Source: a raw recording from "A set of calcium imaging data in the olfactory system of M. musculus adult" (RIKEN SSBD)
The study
In vivo two-photon GCaMP imaging of the adult mouse olfactory system (sensory neuron cell bodies, their axon terminals in glomeruli, and mitral/tufted cells), comparing activity during nasal airflow and during odors at several dilutions.

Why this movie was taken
It is one recording of many, not chosen for what it shows, and may be uneventful. A living, tracheotomized mouse receives artificial sniffing (one cycle per 0.6 s, inferred) and ethyl hexanoate 1:100 (inferred from the file label) for 12 s. Onset at about 55 s is inferred from signal timing in sampled trials of the series; no stimulus trace exists. GCaMP3 reports calcium in olfactory bulb mitral/tufted cells, inferred to be dendrites in glomeruli. Both panels show the same 441 x 24 µm strip (0.66 µm per pixel, enlarged 3x). Top: fluorescence, gray, lightly smoothed. Bottom: dF/F against the 48-53 s mean, 4 µm blur: black no change, red +30%, yellow +80%, white +150% or more, blue -25%, cyan -50%. Detector offset is not subtracted. Frames are 0.102 s apart, each the mean of 3 scans, covering 48.0-75.8 s of an 81 s recording. No motion or bleaching correction.

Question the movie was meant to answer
Does calcium in mitral/tufted cells change around the odor exposure, and if so where in the strip, when, in which direction, and with what relation to the sniff cycle?

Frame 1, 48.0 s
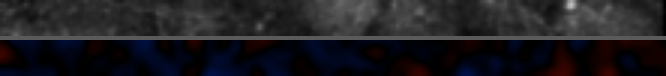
The strip crosses the input layer of a living mouse's olfactory bulb, where mitral and tufted cells probably spread their dendritic tufts inside glomeruli. Each glomerulus collects axons from sensory neurons that share one odorant receptor. From other work, those axons release glutamate onto the tufts, directly and through external tufted cells, while periglomerular and short-axon cells inhibit locally and between glomeruli. GCaMP3 reports the resulting dendritic calcium, but its slow decay blurs spike timing and it shows weak inhibition poorly.

Because the mouse breathes through a tracheal tube, nasal airflow is set by the artificial sniff, about every 0.6 s. Airflow alone can drive sensory neurons mechanically, so the tufts may already carry a sniff rhythm before ethyl hexanoate, an ester, arrives near 55 s. The test is which tufts that odor excites or suppresses, and whether the rhythm changes.

At this moment the tufts are in their pre-odor state. Resting fluorescence forms broader, brighter patches about the size of glomerular neuropil, separated by dimmer gaps, plus one compact bright spot that could be a soma or a thick dendrite. Calcium differs from its baseline mean only in small, weak patches of both signs, so noise, slight tissue movement or sniff-phase activity could each explain them; one frame cannot separate these.

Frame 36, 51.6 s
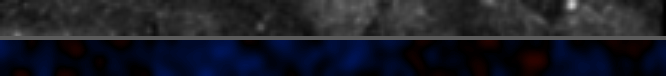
The tufts stay in their pre-odor state but probably already follow the artificial sniff. Calcium rises and falls by only about 1-4% every 0.6 s, nearly in step along the strip. The swing is largest in the brightest neuropil patch and around the compact bright spot, and smallest in the neuropil between them. Airflow bending sensory neurons mechanically, as known from other work, would give such a rhythm without odor. Its unequal size fits glomeruli with different airflow drive, though a small cyclic focus shift could add to it.

The brief events follow this beat. Near 48.7 s the glomerulus-sized stretch toward the dimmer end rises by up to 7%, and so do the brightest patch and the tissue around the spot, as at a shared sniff peak. By 51.6 s much of the strip sits 3-7% low, a shared sniff trough that involves no glomerulus-specific inhibition. Cycles differ in height, so either airflow drive varies from sniff to sniff or noise adds to it.

The resting neuropil patches and the bright spot keep their positions, with sideways drift below about half a micrometre.

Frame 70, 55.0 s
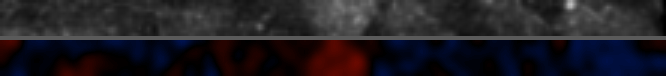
The mitral/tufted dendrites of one glomerulus have probably begun responding to ethyl hexanoate. Until 54.9 s the brightest neuropil patch, in the middle of the strip, only followed the weak sniff rhythm near baseline; at 55.0 s, within a single 0.1 s step, calcium rises across nearly its whole width, though still by less than 30%. The rise stops at the dim gap, and the tuft just beyond it stays near baseline. A focus shift would not easily spare that neighbour, so shared excitation from one receptor's axons fits better. A single raised time point could still be a spontaneous burst; persistence will decide.

The dimmer stretches hardly change, and tissue around the compact spot sits about 5% low. This is the usual trough of the airflow rhythm, so it is not evidence of lateral inhibition, and it means the brightest patch rises when the strip should be at its low point.

Earlier, around 52.7 s, two thin processes toward the dimmer end brightened briefly by 5-8%, then faded: either a local dendritic event or fibres moving through focus.

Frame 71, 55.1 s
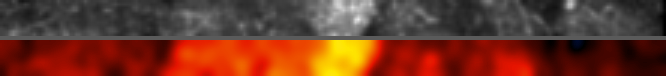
Ethyl hexanoate has most likely reached the nose and driven a near-synchronous burst across several groups of mitral/tufted dendrites. Within 0.1 s, calcium in the brightest tuft climbs from under +30% to about +80%. The dimmer neuropil beside it, away from the compact bright spot, goes from near baseline to roughly +40-50%. No sampled airflow-only moment came close to this, so a sensory volley carried by one sniff fits better than airflow or spontaneous bursting.

The amplitude changes in steps at the edges of glomerulus-sized stretches, as expected if different receptors supply each with different drive. Shared focus change is unlikely, because tissue around the bright spot stays near baseline.

The earlier one-glomerulus reading was too narrow: the tuft beyond the dim gap now rises too, more weakly. The brightest tuft's lead may mean stronger input crossing threshold sooner, but a tenth of a second cannot separate that from simply a larger response. No clear suppression is visible.

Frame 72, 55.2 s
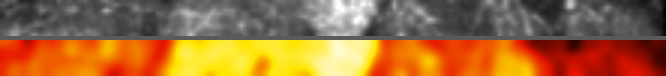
The odor-evoked burst is still building and has now recruited dendrites along almost the whole strip. In 0.1 s, calcium in the brightest tuft climbs from about +80% toward +150%, and the dimmer neuropil beside it roughly doubles to about +80-90%. The tuft beyond the dim gap and the far stretch on the opposite side go from about +15-20% to roughly +40-55%, as fine processes brighten in place.

The weaker stretches are not clearly late. Traced back to baseline, the rises of the far stretch, the neighbour and the tuft beyond the gap begin within about 0.03 s of each other, well under one sampling step. Only the brightest tuft leads, by about 0.05 s, and it does so in three repeat trials too. One sniff-borne volley therefore probably reaches all these glomeruli almost together, with the most strongly or sensitively driven one crossing threshold first. At 1:100, ethyl hexanoate may engage lower-affinity receptors too; lateral excitation or out-of-focus glow could also contribute.

Tissue around the compact bright spot, previously near baseline, now rises weakly to about +20%. The response steps persist, again arguing against a focus shift.

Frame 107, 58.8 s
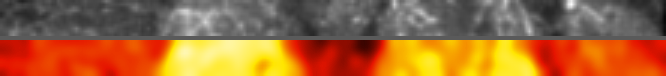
The glomeruli now answer every sniff but follow different courses, probably while odor continues. Calcium in the neighbour of the brightest tuft, the tuft beyond the dim gap and the far stretch pulses together every 0.6 s, swinging by roughly 20-35 points of dF/F, as expected if each breath of odor sends a new sensory volley.

The brightest tuft holds its ceiling through only three sniffs. From 56.5 s it falls, with small bumps on the next two, to about +40% by 57.5 s and +20% now. Its neighbour still peaks near +106-119% and dips to about +75%. The volleys therefore continue, and neither odor ending nor a shared focus change explains the collapse. Adaptation or depolarization block of high-affinity sensory neurons could; glomerular adaptation to strong odor has been traced to the periphery (PMC4585128). Local inhibition is an alternative. The tuft beyond the gap keeps swinging between about +50 and +80%.

Dendrites around the compact bright spot climb over several sniffs, peak near 57.0 s at about +130%, then fall to roughly +40%. On the way down their pulses come when the other glomeruli are at their troughs. Weaker input gathering over sniffs, or inhibition timed by the active glomeruli, could explain this.

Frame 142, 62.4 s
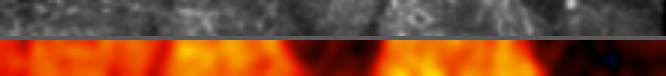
The odor response is thinning out glomerulus by glomerulus while sniff-locked volleys continue. Dendrites around the compact bright spot fall from about +40% to below +20% by 60.0 s and reach baseline by 61.7 s, losing their pulses as they go. Having peaked late, they still finish early, so a simple delay of the same response does not explain them. Input adaptation or accumulating inhibition could; the faint dip below baseline is too small to show suppression.

The neighbour of the brightest tuft declines smoothly rather than in a step: its sniff peaks shrink from about +105% to +65% and its troughs from +75% to +45%, as expected of gradual adaptation. The tuft beyond the dim gap loses less, peaking at about +60-80% to the end. The far stretch loses nothing, still pulsing between about +25 and +50%, perhaps because weaker sensory drive adapts less. Thus peak size does not predict persistence.

These three stretches rise and fall almost exactly together, within a few hundredths of a second, while the silenced brightest tuft between them varies by only about 1%. That contrast makes the pulses neural rather than tissue movement, which would have moved the silent tuft's sharp borders too.

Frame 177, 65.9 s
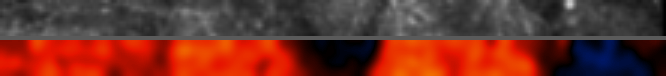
Dendrites around the compact bright spot have probably moved from a finished response into mild suppression. Their calcium slips just below baseline near 63 s and reaches about -4 to -5% on average, near -10% in patches, by 65.3-65.9 s. Before odor, dips this deep lasted only for a sniff trough; now the fall is sustained. The airflow rhythm of about 4% seen there before odor has also shrunk below 1%, so these dendrites seem to have lost their resting drive. The brightest tuft, back at baseline, has lost most of its rhythm too. Periglomerular or short-axon inhibition from the still-active glomeruli could silence resting activity here, as could sensory neurons blocked or adapted by the odor. Slow bleaching could lower the mean but would not abolish a rhythm.

Elsewhere the volleys go on. The tuft beyond the dim gap, its counterpart across the silent brightest tuft and the far stretch still pulse together, reaching about +55-70%, +55% and +45-55% at sniff peaks and falling by about 20 points in between. The first has declined a little since 63 s and the other two hardly at all, so adaptation is now slow. Odor offset is not expected until about 67 s.

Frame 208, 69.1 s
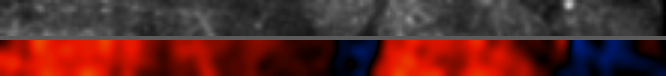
The odor-driven volleys stop, probably because ethyl hexanoate is withdrawn. The last full sniff pulse peaks near 66.7 s, the twentieth since onset, matching a 12 s exposure. After 67.0 s the common pulse that had swung three stretches by 20 points or more is gone.

A smaller rhythm remains, with changed timing. The far stretch still pulses at sniff rate between about +18 and +35%, but the brightest tuft's neighbour now peaks when the far stretch is low, as at 68.1 and 68.6 s. Both had pulsed together in odor, and the same reversal occurs in three repeat trials. One guess is that airflow alone now drives the neighbour at its own sniff phase, while lingering odor keeps the far stretch on the odor phase.

The neighbour otherwise fades from about +45% to +15%, with a branched process inside it lasting longest. The tuft beyond the dim gap still averages above +25%, some 2 s after expected offset and longer than GCaMP3 decay alone should allow, so lingering odor or circuit activity probably sustains it. Around the compact spot the dip is deepest near 67.8 s, about -7 to -9%, with almost no rhythm; by 69.1 s it is lifting.

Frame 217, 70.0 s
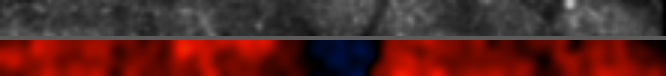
The odor response is still fading, while dendrites around the compact bright spot come back to life. Their calcium crosses baseline near 69.3 s and reaches about +15% by 70.0 s, with sniff pulses returning. This is some 2.5 s after the odor volleys stopped, and repeat trials show the same return within a few tenths of a second. A timed return like this fits release from inhibition, or recovery of adapted or blocked sensory neurons, better than chance drift.

The opposed rhythm of the strip continues. The far stretch falls from about +30% to +16% between 69.8 and 70.1 s as the brightest tuft's neighbour and the dendrites near the spot rise to about +18%, and a similar exchange occurs one sniff earlier. A loss of nearly half in 0.3 s is no faster than the drops between odor sniffs, so calcium can explain it. A small focal shift may still alter fine processes.

The tuft beyond the dim gap sinks from about +30% to +20%. The brightest tuft lies about 4% below baseline and its rhythm is almost absent, much smaller than before odor, so it probably remains suppressed or deprived of input.

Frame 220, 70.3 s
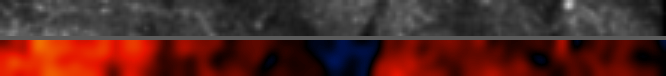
The far stretch and the brightest tuft's neighbour complete another half-cycle of their opposed sniff rhythm, so nothing lasting has changed. The neighbour fades from about +18% toward +10%, while the far stretch climbs from +16% at 70.1 s to about +33% at 70.3 s. Dendrites around the compact spot fall with the neighbour, from about +17% to +9%.

The far stretch brightens over its whole width and stops at a sharp border, as expected for one glomerulus or a small group of them firing on this sniff. Calcium swings of similar speed occurred between odor sniffs, so the neighbour's loss does not require movement. Small changes in fine processes near the border leave room for a slight focus shift as well. Airflow timed differently at different sensory neurons, or inhibition that delays some tufts within the sniff, could set the opposed phases.

The brightest tuft stays mildly below baseline throughout and takes almost no part in the rhythm. The tuft beyond the dim gap holds near +15-20%.

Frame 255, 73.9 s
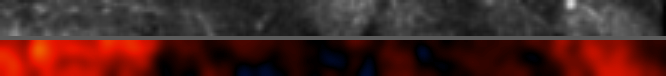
Dendrites around the compact bright spot continue their return to activity, now strongly sniff-locked. Their sniff peaks climb from about +23% at 70.6 s to +35% by 72.5 s and hold near there until 73.6 s, with troughs mostly between +10 and +25%. Their rhythm is now larger than before odor, so they have not merely recovered but are probably more excitable or more strongly driven by airflow. Recovery from sensory adaptation, or rebound as inhibition lifts, could do this. The whole glomerulus-sized stretch brightens together and repeat trials do the same, which makes a chance focus shift unlikely.

The other glomeruli drift toward rest. The tuft beyond the dim gap fades from about +20% to +5%, ending its long after-response, and the brightest tuft's neighbour settles near +5%. The brightest tuft's mild dip ends by about 72.7 s, and a weak sniff rhythm returns to it, as expected if after-odor suppression or blocked input were recovering. Bleaching would not reverse in this way.

The far stretch still pulses between about +16 and +30%, opposite in phase to the dendrites around the spot, so its lingering signal is active rather than a fixed displacement.

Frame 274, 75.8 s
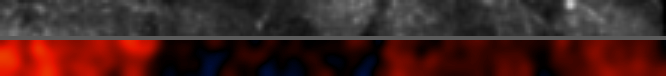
The two ends of the strip keep alternating at the sniff period, most likely because airflow drives their dendrites at opposite phases. Those around the compact bright spot peak near 74.3, 74.8 and 75.5 s at about +30%, falling to about +15-17% between peaks. The far stretch does the reverse, between about +28 and +17%. In other work, mitral and tufted cells of anesthetized mice also lock to different sniff phases (PMC7378796), so opposite timing can be neural.

Movement is a weaker explanation. At the sniff rate the tissue shifts sideways by no more than about 0.1 µm, and the dendrites by the spot lose calcium no faster than they and other tufts did during odor. Fine processes there brighten in step with the neuropil around them. A cyclic change in focal depth cannot be fully excluded without a second marker.

Both ends stay above baseline even in their troughs, so residual activity persists some 9 s after expected offset. Before odor the whole strip pulsed nearly in step; only the far stretch now stands against the rest, as if still under some odor influence. The middle glomeruli remain near rest, the tuft beyond the dim gap rising only slightly at the end.

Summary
Sensory axons sharing one receptor excite the mitral/tufted dendrites of one glomerulus, while local interneurons can restrain them. Before odor these dendrites carried a weak rhythm of about 1-4% every 0.6 s, nearly in step along the strip, probably driven by airflow. At 55.0 s calcium rose in the brightest tuft, and by 55.2 s in almost the whole strip. From then on its neighbour, the tuft beyond the dim gap and the far stretch pulsed together with each sniff, about 20-35 points of dF/F, until near 66.8 s, when odor probably ended after 20 sniffs. The brightest tuft held its peak for only three sniffs and fell to about +40% by 57.5 s. Its neighbour declined smoothly. Dendrites around the compact bright spot peaked late, near 57.0 s, reached baseline by 61.7 s, dipped slightly and became active again from about 69.3 s. The tuft beyond the gap outlasted odor, nearing baseline by 73.9 s. Such differences probably reflect unequal receptor drive, adaptation and inhibition. Three repeat trials reproduce these courses.

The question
Largely answered. Calcium rises at 55.0-55.2 s near the inferred odor onset: 48.0 s shows rest, 55.1 s the glomerulus-sized steps. Almost the whole strip is excited. The brightest tuft and its neighbour exceed the rest, but the detector offset shrinks percentages in dim tissue, so exact ranking is unsafe. By 62.4 s the brightest tuft and the dendrites around the spot are near baseline while other glomeruli remain active. Decreases are small: at most about -9% around the spot near 67.8 s and -5% in the brightest tuft near 70 s. They recur in repeats and come with loss of the local sniff rhythm. The sniff relation is clear: three glomerular groups peak within a few hundredths of a second of each other during odor, while the spot's dendrites pulse in opposition during their decline. After odor, the far stretch opposes the rest of the strip. Focal movement is an unlikely main cause. Without stimulus or airflow traces, or a blank trial, odor causation and absolute sniff phase remain inferred.

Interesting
1. The first tuft to respond fails after three sniffs while its neighbours go on answering each sniff, and even its pre-odor airflow rhythm nearly disappears until after 71 s. Its sensory neurons may enter depolarization block or adapt, or inhibition may shut it down. The collapse is near certain, its cause open. Imaging axon terminals across dilutions would separate input failure from inhibition; local GABA-receptor blockade would test the latter.

2. Dendrites around the compact spot build up over several sniffs, peak about 2 s late, pulse against the others and finish early. Slow recruitment followed by accumulating, sniff-timed inhibition could explain this. I am confident of the timing, not the mechanism. Local glutamate- and GABA-receptor blockers would test it.

3. About 2.5 s after odor offset, those same dendrites leave their dip and pulse more strongly than before odor, opposite to the far stretch. Rebound from inhibition, or recovered sensory neurons responding to airflow, could explain this. Confidence in the event is high, in its cause low. Blank-air trials, an airflow trace, a calcium-insensitive red marker and dendritic voltage imaging could decide.

